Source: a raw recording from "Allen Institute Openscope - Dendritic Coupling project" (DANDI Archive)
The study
Awake head-fixed mice, free to run on a wheel, watch Gabor-patch sequences and natural movies that become habitual and are violated in later sessions. The project asks whether coupling between apical dendrites and cell bodies of pyramidal neurons depends on how well visual input matches predictions.

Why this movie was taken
It is one recording of many, not chosen for what it shows, from a session with no violations. Male mouse 656228 (Cux2-CreERT2;Camk2a-tTA;Ai93, 95 days old), posteromedial visual area; layer 2/3 pyramidal neurons express GCaMP6f, brighter when calcium rises with activity. Two planes were recorded simultaneously: left, nominal 52 µm, aimed at apical dendrites (may include upper somata); right, nominal 152 µm, aimed at cell bodies. A bright cell can ghost at the same spot in the other panel (crosstalk). Blank screen 0 to 9.8 s, then Gabor sequences ('rotate' block; four 0.3 s images, 0.3 s blank, every 1.5 s) to 50.1 s. Running speed reads 0 cm/s throughout. 160 frames over 50.12 s, three raw frames (9.5 Hz) averaged per frame, about 0.31 s each, so single images are barely resolved. Motion-corrected and denoised by the authors; contrast fixed separately per panel, gamma 0.7; scale not recorded; picture may be rotated or mirrored.

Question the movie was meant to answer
Which structures in each plane change brightness, when relative to the blank screen and Gabor sequences, and do changes in the two planes coincide?

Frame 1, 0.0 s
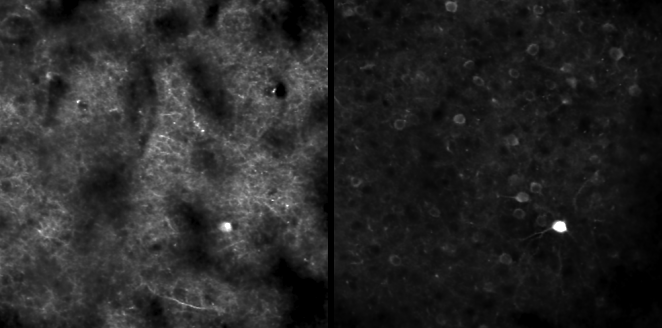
Layer 2/3 pyramidal neurons of posteromedial visual cortex are at rest before a blank screen, with the mouse stationary and most cell bodies dim. In the deeper plane these somata appear as faint rings because GCaMP6f is largely kept out of the nucleus. The shallow plane is dominated by a dense felt of fine processes, probably mostly their apical tufts in layer 1, with a few dendrite segments and beads standing out. The dark bands across it are probably blood vessels and their shadows.

Inputs reaching the soma and basal dendrites drive spiking, whereas tufts also receive long-range feedback thought to carry context or predictions. Back-propagating spikes and local dendritic events can both raise tuft calcium, so shared brightening alone would not give the direction of coupling. The Gabor sequences will test whether visual drive recruits both compartments together.

One soma is saturated and its dendrites are visible. It could be strongly active, or it could hold high resting calcium or excess indicator, as nucleus-filled unhealthy cells do; a single frame cannot decide. The bright spot at its matching position in the shallow plane is probably crosstalk, so it should not count as tuft activity. Brighter tuft segments likewise may reflect calcium or simply thickness and expression.

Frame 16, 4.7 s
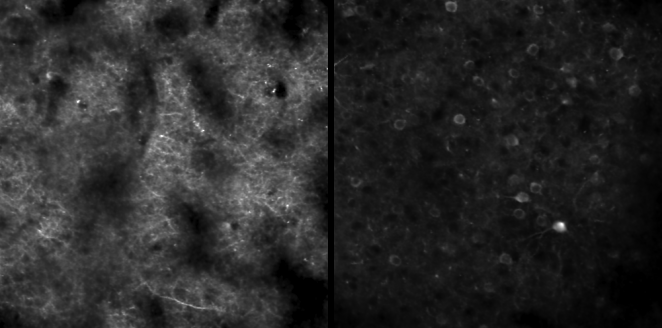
Sparse spontaneous activity continues in these layer 2/3 neurons before any Gabor appears. The saturated soma was in a large calcium transient, not just statically bright: it declines over several seconds, and its shallow-plane twin fades with it, as crosstalk should. GCaMP6f usually decays within about a second, so this slow fall probably reflects spiking that tailed off or slow calcium clearance. The cell stays the brightest and looks filled, so high resting calcium or excess indicator also remains possible.

At 0.6 s several tuft segments flash, back near baseline by 1.6 s, while a short process in the deeper plane flashes at a non-matching position, so crosstalk does not explain it. They could belong to one neuron whose spike burst spread into its tuft, but no connection is visible. At 2.5 s another soma brightens briefly without an obvious tuft partner. By 4.7 s new shallow beads and a deep process at the field edge are bright, again without a visible soma. Coincidence is therefore occasional, and a partner may lie outside either thin plane.

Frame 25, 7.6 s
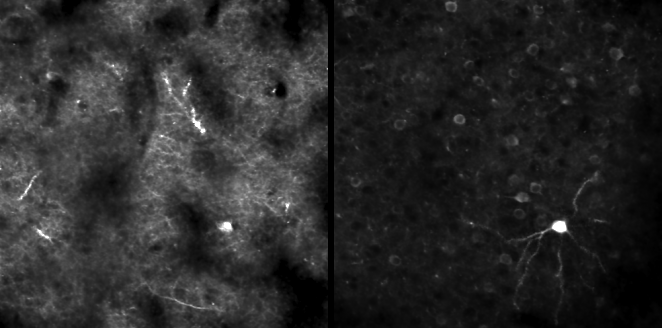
The brightest layer 2/3 neuron fires again, probably in a strong spike burst, while the screen is still blank, so no Gabor drove it. After staying quiet to 6.9 s, its soma and dendrites start rising at 7.2 s. By 7.6 s the soma saturates and calcium lights its dendrites on several sides, as expected if back-propagating spikes open voltage-gated calcium channels throughout the arbor. Its capacity for fresh transients makes a purely static, unhealthy fill less likely, though high baseline calcium or excess indicator remains possible.

Scattered tuft segments in the shallow plane brighten in the same interval, including beaded branches beside a vessel and two separate stretches far across the field. Their positions do not match the deep dendrites, so they are not crosstalk, unlike the spot at the soma's matching position. The beaded branches rise in step with this neuron's dendrites and may be its tuft. A ring-shaped soma elsewhere peaks at 7.2 s without a shallow ghost, so the distant stretches could belong to that cell instead. Most other somata stay unchanged, so this is not population-wide activation. The order of soma and tuft is unresolved. The beads and edge process bright at 4.7 s had faded by 5.7 s.

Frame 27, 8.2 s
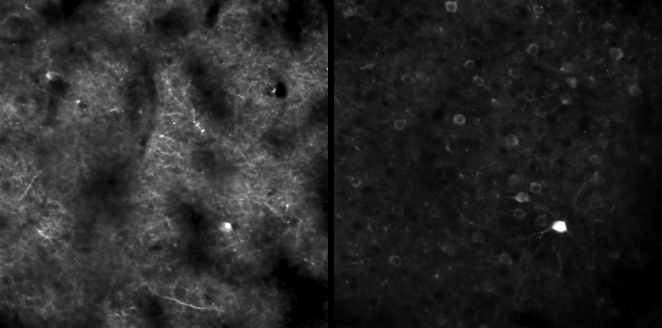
The burst is over, and calcium is being cleared from this neuron's dendrites faster than the clipped soma reveals. The deep dendrites have dimmed clearly by 7.9 s, and by 8.2 s only the proximal stretches and traces of the longer branches remain, a fall consistent with GCaMP6f's usual decay after a brief burst. Thin dendrites have more membrane per volume, so pumps and exchangers generally clear them sooner. The soma still saturates, which hides any decline, but its probable crosstalk spot in the shallow plane shrinks, suggesting that somatic calcium is falling too, with a half-time of about 0.7 s against about 0.3 s in the dendrites.

The beaded tuft branches by the vessel and the two distant segments fade over the same interval, leaving only a few beads bright. The beaded branches decay as fast as the deep dendrites, which fits one neuron's arbor, but indicator kinetics alone would make separate brief events fade alike. The distant segments linger slightly longer, and the ring-shaped soma that peaked at 7.2 s is also settling, so they may belong to another cell. The long shallow process that stays bright is probably a steadily labelled neurite. Other somata barely change, and the screen is still blank.

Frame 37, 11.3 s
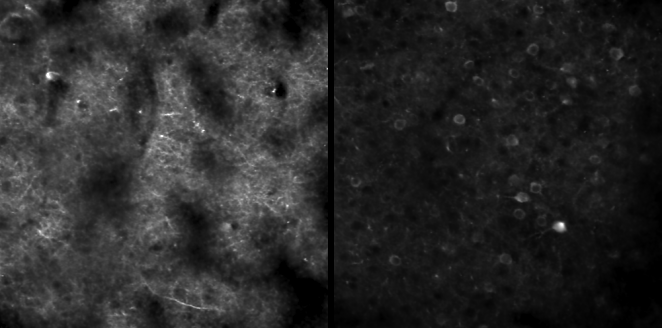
The first Gabor sequence begins at 9.8 s without recruiting the population: most layer 2/3 somata keep their blank-screen brightness. One ring-shaped soma fires strongly, rising at 9.8 s, peaking at 10.1 s and nearly settled by 10.7 s. That coincides with stimulus onset, but the cell also fired at 7.2 s on the blank screen, so one event cannot be credited to the Gabors.

In layer 1, a branched process at the field corner is dim at 9.8 s, saturates by 10.4 s, stays bright at 10.7 s and has largely faded by 11.3 s. A short deep process at the field edge peaks with it at 10.4 s. It lies apart from the shallow branches and is too bright to be their crosstalk, so it is probably the same neuron's trunk, with the soma out of view. This suits a strong calcium transient, either back-propagated or locally generated.

The brightest neuron's calcium keeps falling over about three seconds and no longer clips most of its soma. By 11.3 s short tuft segments and beads near the vessel brighten without a new burst there, so they probably belong to other neurons or reflect local events.

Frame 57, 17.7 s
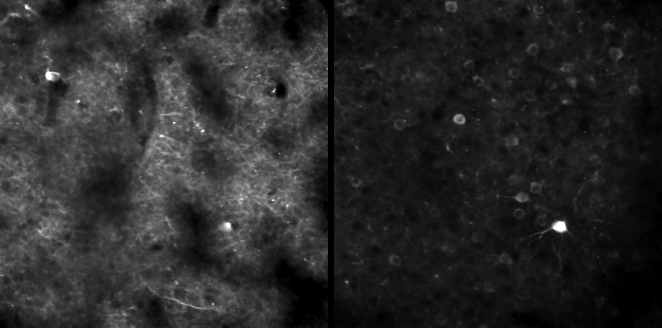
A distributed set of tuft branches fires together while the rest of the layer 2/3 network stays quiet through several Gabor sequences. After only a weak flare of three segments far from the vessel near 13 s, at least five segments around the vessel saturate by 15.1 to 15.4 s as a short deep process flashes at a non-matching position. All are near baseline by 16.7 s. These include segments that brightened weakly at 11.3 s, so repeated co-activation suggests one neuron's tuft, with the deep process possibly its trunk; no soma or connection is visible.

From 16.7 to 17.7 s one ring-shaped soma stays bright. A deep process at the field edge and the three distant segments brighten with it at 17.0 s, making them candidate partners. The brightest neuron bursts as well, its soma saturating and peaking at 17.3 s, but its deep dendrites brighten only about half as much as at 7.6 s. The beaded branches that joined it then stay dim, so weaker spiking may not invade the tuft. The vessel-side segments do not join either. The corner process fires again with its deep companion, and a bright shallow body fills. Most somata remain unchanged, and these few events show no clear locking to the sequences.

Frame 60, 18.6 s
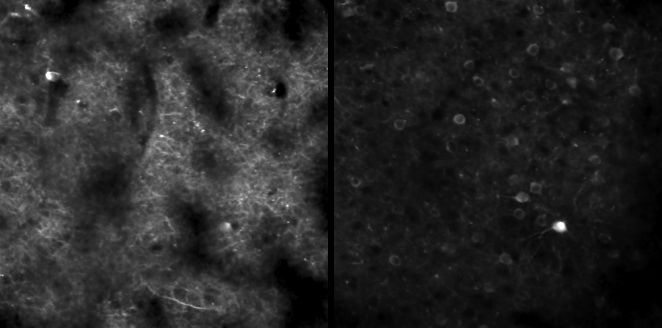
The brightest layer 2/3 neuron has stopped bursting and is clearing calcium while Gabor images are still being shown, so the stimulus is not holding it active. Its fine dendrites dim progressively and its soma is partly unclipped by 18.3 s. The probable crosstalk spot in the shallow plane shrinks steadily alongside, so that fading is not tuft recovery. The ring-shaped soma that had brightened by 16.7 s also declines smoothly, without a fresh transient, as GCaMP6f does once spiking ends.

Activity instead appears weakly elsewhere: one ring-shaped soma toward the field edge and a small deep process near it brighten briefly, peaking at 18.3 s and already fading at 18.6 s. This falls within a Gabor sequence, so a visual response is possible, but one small event cannot establish it.

In layer 1, the corner process brightens again by 18.3 s, together with its deep companion, as the big neuron fades, so the two are probably not parts of one cell. The vessel-side tuft segments stay quiet.

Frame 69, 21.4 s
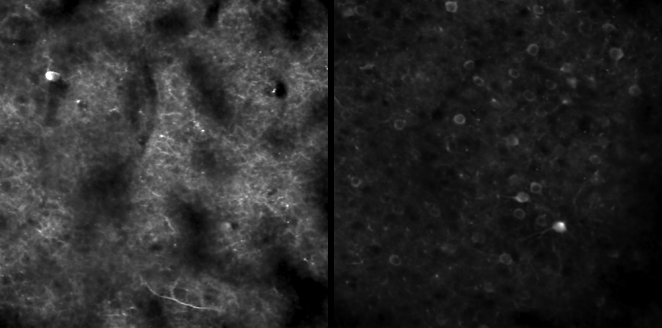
The imaged layer 2/3 network is mostly quiet while further Gabor sequences begin, so repeated visual drive alone is not enough to recruit it visibly. Most ring-shaped somata hold their level, the one that brightened around 18 s is back at baseline by 18.9 s, and the vessel-side tuft segments show no new joint flash.

The brightest neuron keeps losing calcium without a fresh burst. Its soma unclips further but is still bright at 21.4 s, several seconds after its burst and longer than GCaMP6f's usual decay. Slow clearance, high resting calcium or low-rate firing could each explain that tail. The probable crosstalk spot in the shallow plane fades almost completely alongside it.

The shallow corner process dims by 19.5 s and is near baseline by 21.4 s, and its deep companion fades with it; no soma is visible. The bright shallow body nearby stays lit and fills again to its earlier level, which suggests sustained calcium or strong labelling in an upper soma or thick dendrite rather than a brief response.

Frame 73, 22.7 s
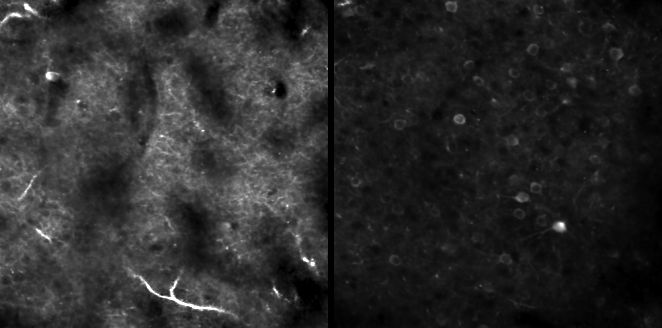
Dendrites scattered across layer 1 enter a strong, nearly synchronous calcium transient, while layer 2/3 somata show little matching activity. They are quiet through 22.1 s. By 22.4 s the corner process, the long branched dendrite, two segments on the opposite side and a beaded cluster near the dark edge have brightened, and most are brighter still at 22.7 s. They may be branches of one tuft or several cells sharing input.

One ring-shaped soma peaks at 22.4 s without a shallow ghost and is already falling at 22.7 s. The deep process at the field edge rises with it, so this soma may pair with that process and the two opposite segments, as at 17.0 s; no connection is visible. The deep process beside the corner fires too, at a non-matching position, so it is probably the corner neuron's trunk and marks a second cell. A faint deep streak along the long dendrite does match in shape and is probably crosstalk. The brightest neuron does not burst again, and the bright shallow body dims, so neither seems to drive this event.

A sequence began near 21.8 s, so visual drive is possible, though earlier sequences did not evoke this reliably. The long dendrite, earlier called steadily labelled, is clearly capable of activity.

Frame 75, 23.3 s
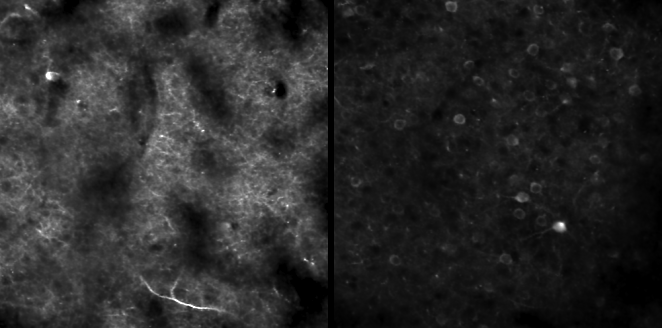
The layer 1 dendrites stop their shared calcium transient and clear it together within about 0.6 s, as GCaMP6f does after brief activity rather than a sustained plateau. The corner process, both segments on the opposite side of the cells from the beaded cluster, and the cluster itself are already dimmer at 23.0 s and only traces by 23.3 s. The long branched dendrite thins but stays bright, probably because it was saturated at the peak, and a thick process has less membrane per volume to pump calcium out. Shared onset and decay fit one event, though similar indicator kinetics cannot tell one tuft from several cells.

The ring-shaped soma has almost settled by 23.0 s, ahead of the long dendrite, so it remains a possible partner without proof. The deep process beside the corner fades with the shallow corner branches, as expected of one arbor, whereas the faint deep streak along the long dendrite is probably crosstalk and vanishes with it. Decay begins near the end of the Gabor sequence and its blank, so stimulus offset is not clearly its cause. The brightest neuron still does not burst.

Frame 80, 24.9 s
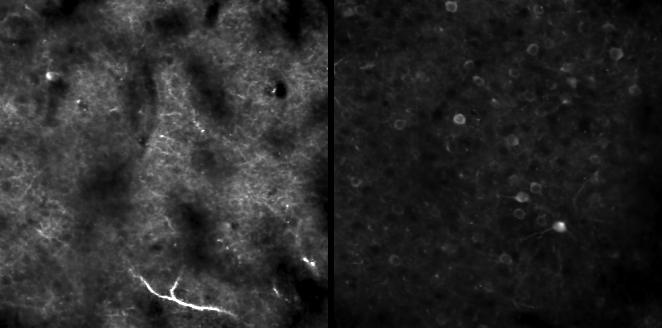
The long layer 1 dendrite fires a second calcium transient about two seconds after the first, but only part of the earlier group joins it. Its calcium keeps clearing until 24.3 s, then both branches saturate by 24.6 s along with the beaded cluster and a short segment near the dark edge; all are still bright at 24.9 s, when a few nearby beads add weakly. The corner process and its deep companion stay dim, so they probably belong to another cell, and the two opposite segments barely move. That weakens the single-tuft reading of the earlier flash.

The ring-shaped soma brightens at 24.6 s too, peaking at 24.9 s with no shallow ghost, as does the deep edge process. Repeated coincidence makes a link to the long dendrite possible, which back-propagating spikes could explain, but this soma fired at 10.1 and 17.0 s without that dendrite, so shared input to separate cells is as likely. Another ring-shaped soma fires briefly at 24.3 s, alone. The brightest neuron's soma does not burst, and the bright shallow body loses its sustained calcium between 24.0 and 24.9 s.

This onset falls near the sequence's end, whereas the previous one came early, arguing against locking to one sequence phase.

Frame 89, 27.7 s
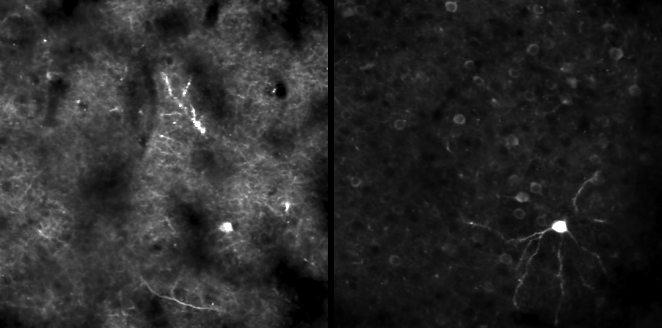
The brightest layer 2/3 neuron fires another strong burst. Its calcium is low and steady through 27.1 s. At 27.4 s its soma and deep dendrites begin to rise, and by 27.7 s the soma saturates and dendrites light up around it, as back-propagating spikes would produce. The spot at the soma's matching shallow position is probably crosstalk.

In layer 1, beaded branches beside the vessel saturate by 27.7 s, as does a small spot farther away. They do not match the deep dendrites, so this is probably real tuft activity. These branches also joined this cell at 7.6 s, so they are probably its tuft, and they are distinct from the vessel-side segments of 15.4 s, which stay nearly dark here. At 27.4 s the tuft had not yet moved, so somatic spiking probably came first, though one averaged frame cannot exclude a small early tuft event. The burst falls late in a Gabor sequence or its blank, and one came before any Gabor, so visual drive is not required.

The long dendrite and beads by the dark edge had mostly cleared by 25.8 s. A pyramidal soma then fires briefly around 26.5 s, and the ring-shaped soma at 26.8 s with a weak rise of the edge process but no long-dendrite flare, which weakens that pairing.

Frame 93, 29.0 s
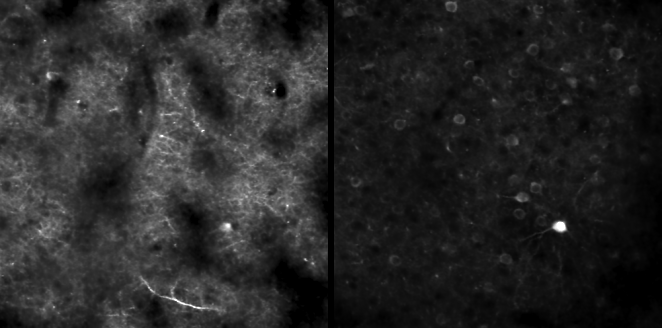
Two neighbouring sets of tuft branches now separate in time, so they probably belong to different neurons. The beaded branches that lit with the brightest neuron's burst dim sharply by 28.4 s, as do its deep dendrites. This matched rise and fall supports a soma-tuft pairing. Its soma stays clipped while its probable crosstalk spot shrinks.

A second set, short segments on both sides of the vessel, flares only at 28.1 s, together with the short deep process, and all fade by 29.0 s. This repeats the 15.4 s event, suggesting one neuron with that process as its trunk, though no soma is visible; the ring-shaped soma stays dim throughout.

This flare falls early in a sequence, whereas the one at 15.4 s came late, so phase-locking is not evident. By 29.0 s the long dendrite brightens again before any rise in the ring-shaped soma, which suggests a local event or another parent cell.

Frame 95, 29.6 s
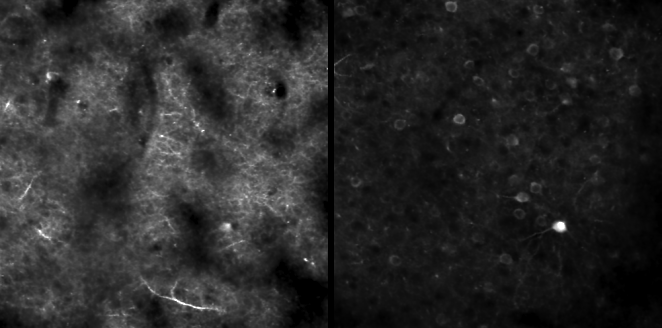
A second group of layer 1 dendrites fires just as the long dendrite's transient passes its peak, so the two are probably separate events. The long dendrite, its side branch and the beads by the dark edge brighten further at 29.3 s and are dimming by 29.6 s. The ring-shaped soma peaks at 29.3 s, without a shallow ghost, one frame after the dendrite started rising; indicator kinetics and averaging prevent reading this as dendrite first.

At 29.6 s, three short tuft segments on the opposite side flare, together with the deep process at the field edge; the process and one segment had already begun to rise with the ring-shaped soma at 29.3 s. Their positions do not match, so crosstalk is unlikely. The edge process could be their trunk. The same combination occurred at 17.0 s, so the ring-shaped soma is a better candidate for this group than for the long dendrite, although no connection is visible.

A sequence starts near 29.3 s: visual drive could explain the second group, whereas the long dendrite began earlier. The brightest neuron keeps clearing calcium.

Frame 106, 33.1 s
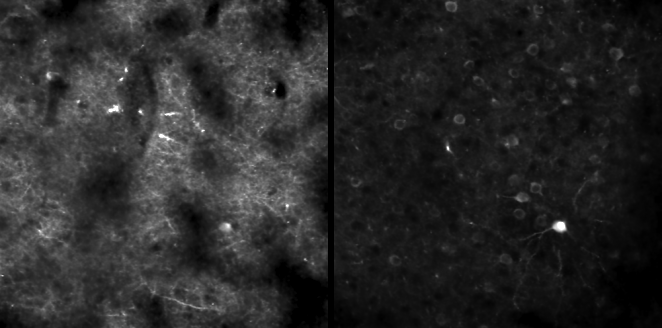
Two neurons' arbors fire nearly together after a brief quiet. From 32.8 s the short tuft segments on both sides of the vessel brighten with the short deep process, and all peak at 33.1 s, repeating the combination seen at 15.4 and 28.1 s. This further recurrence, at non-matching positions, strengthens the reading of one tuft with that process as its trunk, though the connection and soma remain unseen.

The brightest neuron's calcium stops falling by 32.5 s, and its soma and dendrites rise from 32.8 s, indicating renewed spiking. Its candidate beaded tuft is only faintly brighter at 33.1 s, so weak somatic firing has begun without strongly invading it. Shared input could recruit both cells, but coincidence by chance is possible. Onset falls early in a sequence that began near 32.3 s, again without fixed phase.

Earlier, the three-segment group clears by 30.9 s, after its candidate trunk had mostly faded by 30.3 s. The long dendrite declines, and the ring-shaped soma has already settled. A short process crossing the long dendrite and a separate stretch nearby flare strongly together at 31.2 s, probably as parts of another neuron.

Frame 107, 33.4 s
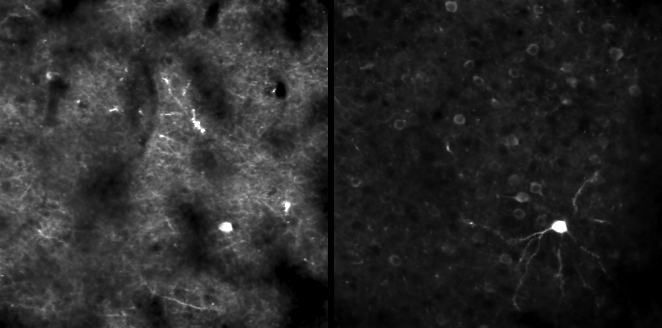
The brightest neuron's burst builds to full strength, and its candidate tuft now joins in. Between 33.1 and 33.4 s its soma clips more fully and its deep dendrites brighten along much of their visible length, as added back-propagating spikes would produce. Over the same step the beaded branches beside the vessel saturate, thinner segments nearby brighten, and the small distant spot flares, repeating the 7.6 and 27.7 s combinations. None of these matches a lit deep structure; the spot at the soma's shallow position is probably crosstalk.

The soma and deep dendrites had been modestly elevated since 32.8 s, while the beads were only faintly bright at 33.1 s. This order fits weak somatic firing that reached the tuft only when the burst strengthened, as at 27.7 s, although tuft input that triggered the stronger burst is not excluded within one averaged frame.

The other vessel-side segments and their candidate trunk already dim together as this tuft peaks, strengthening the two-neuron reading. Their close succession could reflect shared input, including the ongoing Gabor sequence, or chance.

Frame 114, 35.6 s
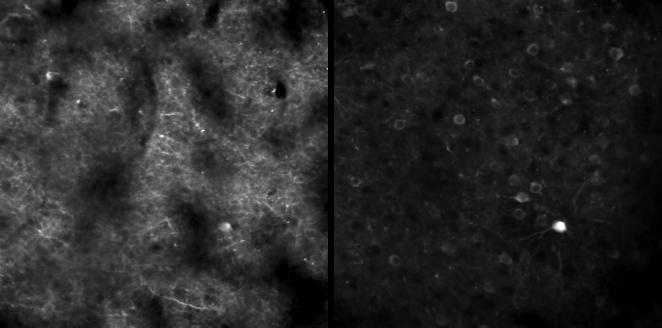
The brightest layer 2/3 neuron stops bursting, and its dendrites and candidate tuft clear calcium together. Deep dendrites, beaded branches and the small distant spot all dim from 33.7 s and are mostly down by 34.0 s, a matched decay that again supports one arbor. The soma clears far more slowly: still bright at 35.6 s, it is only partly unclipped, and its probable crosstalk spot keeps shrinking. Its larger volume per membrane area, or low-rate firing, could explain that tail.

As this arbor decays, the layer 1 corner process fires. It lights at 33.7 s, peaks around 34.0 s and has mostly faded by 35.0 s. The deep process at the neighbouring field edge rises, peaks and falls with it, at a non-matching position, so it is probably this neuron's trunk. The offset supports a separate cell, although three dendrite groups active within about a second could share input. Its rise coincides with a sequence starting near 33.8 s, too close for averaged frames to show whether it came before or after. The next sequence, near 35.3 s, evokes nothing visible by 35.6 s.

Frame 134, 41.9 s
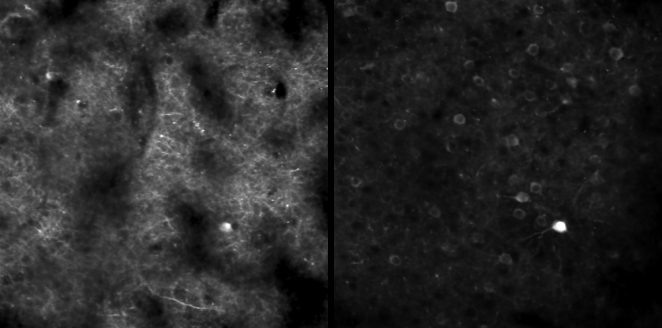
The brightest layer 2/3 neuron fires again, but its candidate tuft responds only weakly. Its calcium climbs in steps from 38.1 s, peaking near 39.1 s with modest brightening of the proximal dendrites, far below the earlier strong bursts. The beaded vessel-side branches brighten slightly at 39.1 s, and the small distant spot slightly at 38.1 to 38.5 s. Both are near baseline by 39.7 s. The soma rises again at 41.0 s without a tuft flare, which supports weaker spiking invading the tuft less. The matching shallow spot is probably crosstalk.

The other vessel-side tuft flares modestly from 37.8 s, peaking with its candidate deep trunk at 38.1 s, just as that firing begins; this repeats their pairing. At 36.0 s, and more weakly near 40.7 s, the ring-shaped soma fires with the deep edge process and the three-segment tuft group, strengthening that candidate arbor while the long dendrite stays quiet. A different ring-shaped soma brightens at 38.5 and 39.7 s without a shallow partner. At 41.0 s the corner process saturates with its deep companion and a short segment beyond the vessel brightens, but both mostly fade by 41.9 s.

Most somata stay quiet, and these events show no consistent Gabor phase.

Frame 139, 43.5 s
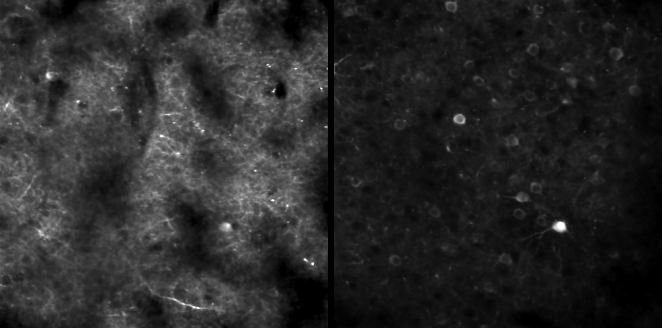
Several candidate neurons fire almost together, giving the clearest joint soma-and-tuft event so far outside the brightest cell. After quiet through 42.9 s, the ring-shaped soma brightens sharply at 43.2 s and peaks at 43.5 s, without a shallow ghost. The deep edge process and the three-segment tuft group rise in the same step and light fully by 43.5 s, as at 17.0 and 29.6 s, which makes this soma their probable partner. Back-propagating spikes would explain the combination, but averaging and different calcium kinetics leave the order open.

By 43.5 s the long dendrite and the beads by the dark edge also brighten, though far less than at 22.7 or 24.9 s despite this soma's strongest transient, so their link to it looks weak. The vessel-side segments begin a weak flare with their short deep process, at non-matching positions, repeating that tuft-trunk pairing. The brightest neuron's soma stops clearing and starts to rise again.

A sequence began near 42.8 s, so shared visual drive is plausible, but most somata stay quiet and similar sequences often fail to recruit these cells. Shared feedback or chance remains possible.

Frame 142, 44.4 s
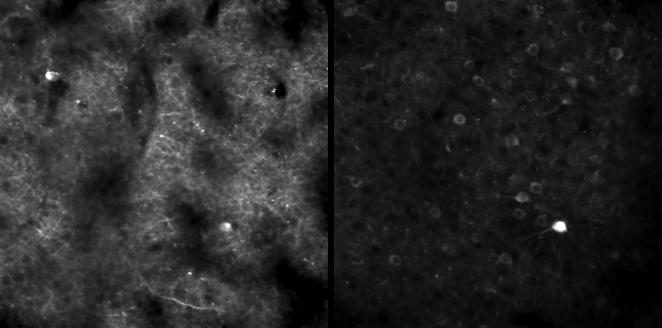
The candidate neurons stop firing and clear calcium over about half a second, though not quite together. The ring-shaped soma and its deep edge process are falling by 43.8 s, while Gabor images are probably still on screen, so stimulus offset is not needed to end it. The three-segment tuft group lags slightly and fades through 44.1 to 44.4 s. The vessel-side segments and short deep process instead peak weakly at 43.8 s and are nearly gone by 44.1 s, which supports a separate cell. The long dendrite lags its beads by the dark edge, as after earlier peaks.

As they fade, the bright shallow body fills progressively through 44.1 and 44.4 s. Its rounded, partly ringed shape and attached process suggest an upper layer 2 soma, and its opposite time course makes it probably a separate active cell. No deep partner appears.

The brightest neuron's soma and its probable crosstalk spot strengthen to a small peak at 43.8 s and then fall, indicating modest renewed spiking. One shallow bead near the long dendrite brightens, but its vessel-side candidate tuft does not join.

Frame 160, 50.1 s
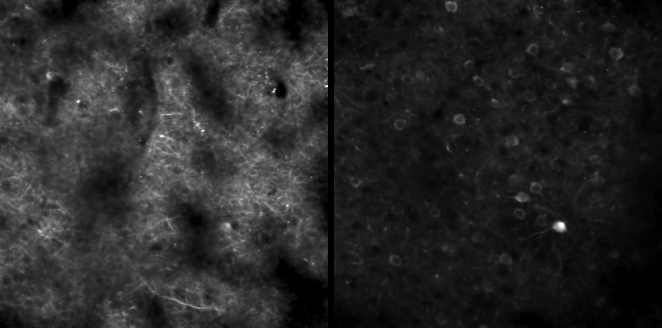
The vessel-side tuft fires once more before the recording ends, alongside a second candidate arbor. At 49.2 s its segments on both sides of the vessel brighten strongly with the short deep process, which further supports the tuft-trunk pairing; most have faded by 50.1 s. The ring-shaped soma near that process rises from 48.9 s and peaks at 49.2 s without a shallow ghost, and two segments of its probable tuft brighten through 49.5 s. It stayed dim at most earlier flares of the vessel-side tuft, so this coincidence more likely reflects shared input or chance than one cell.

The brightest neuron fires again at 46.3 to 46.6 s, relighting its proximal dendrites about half as strongly as in its largest bursts, but its beaded tuft stays dark. It then slowly clears calcium. The upper layer 2 cell fades by 46 s, fires again with a peak at 47.0 s and fades once more by about 48 s. Another ring-shaped soma had fired briefly at 45.7 s.

The 49.2 s flare falls early in a sequence, but many sequences evoke nothing here. Across the recording, soma-tuft coincidence is recurrent within sparse groups; visual drive, causal order and arbor identity remain unresolved.

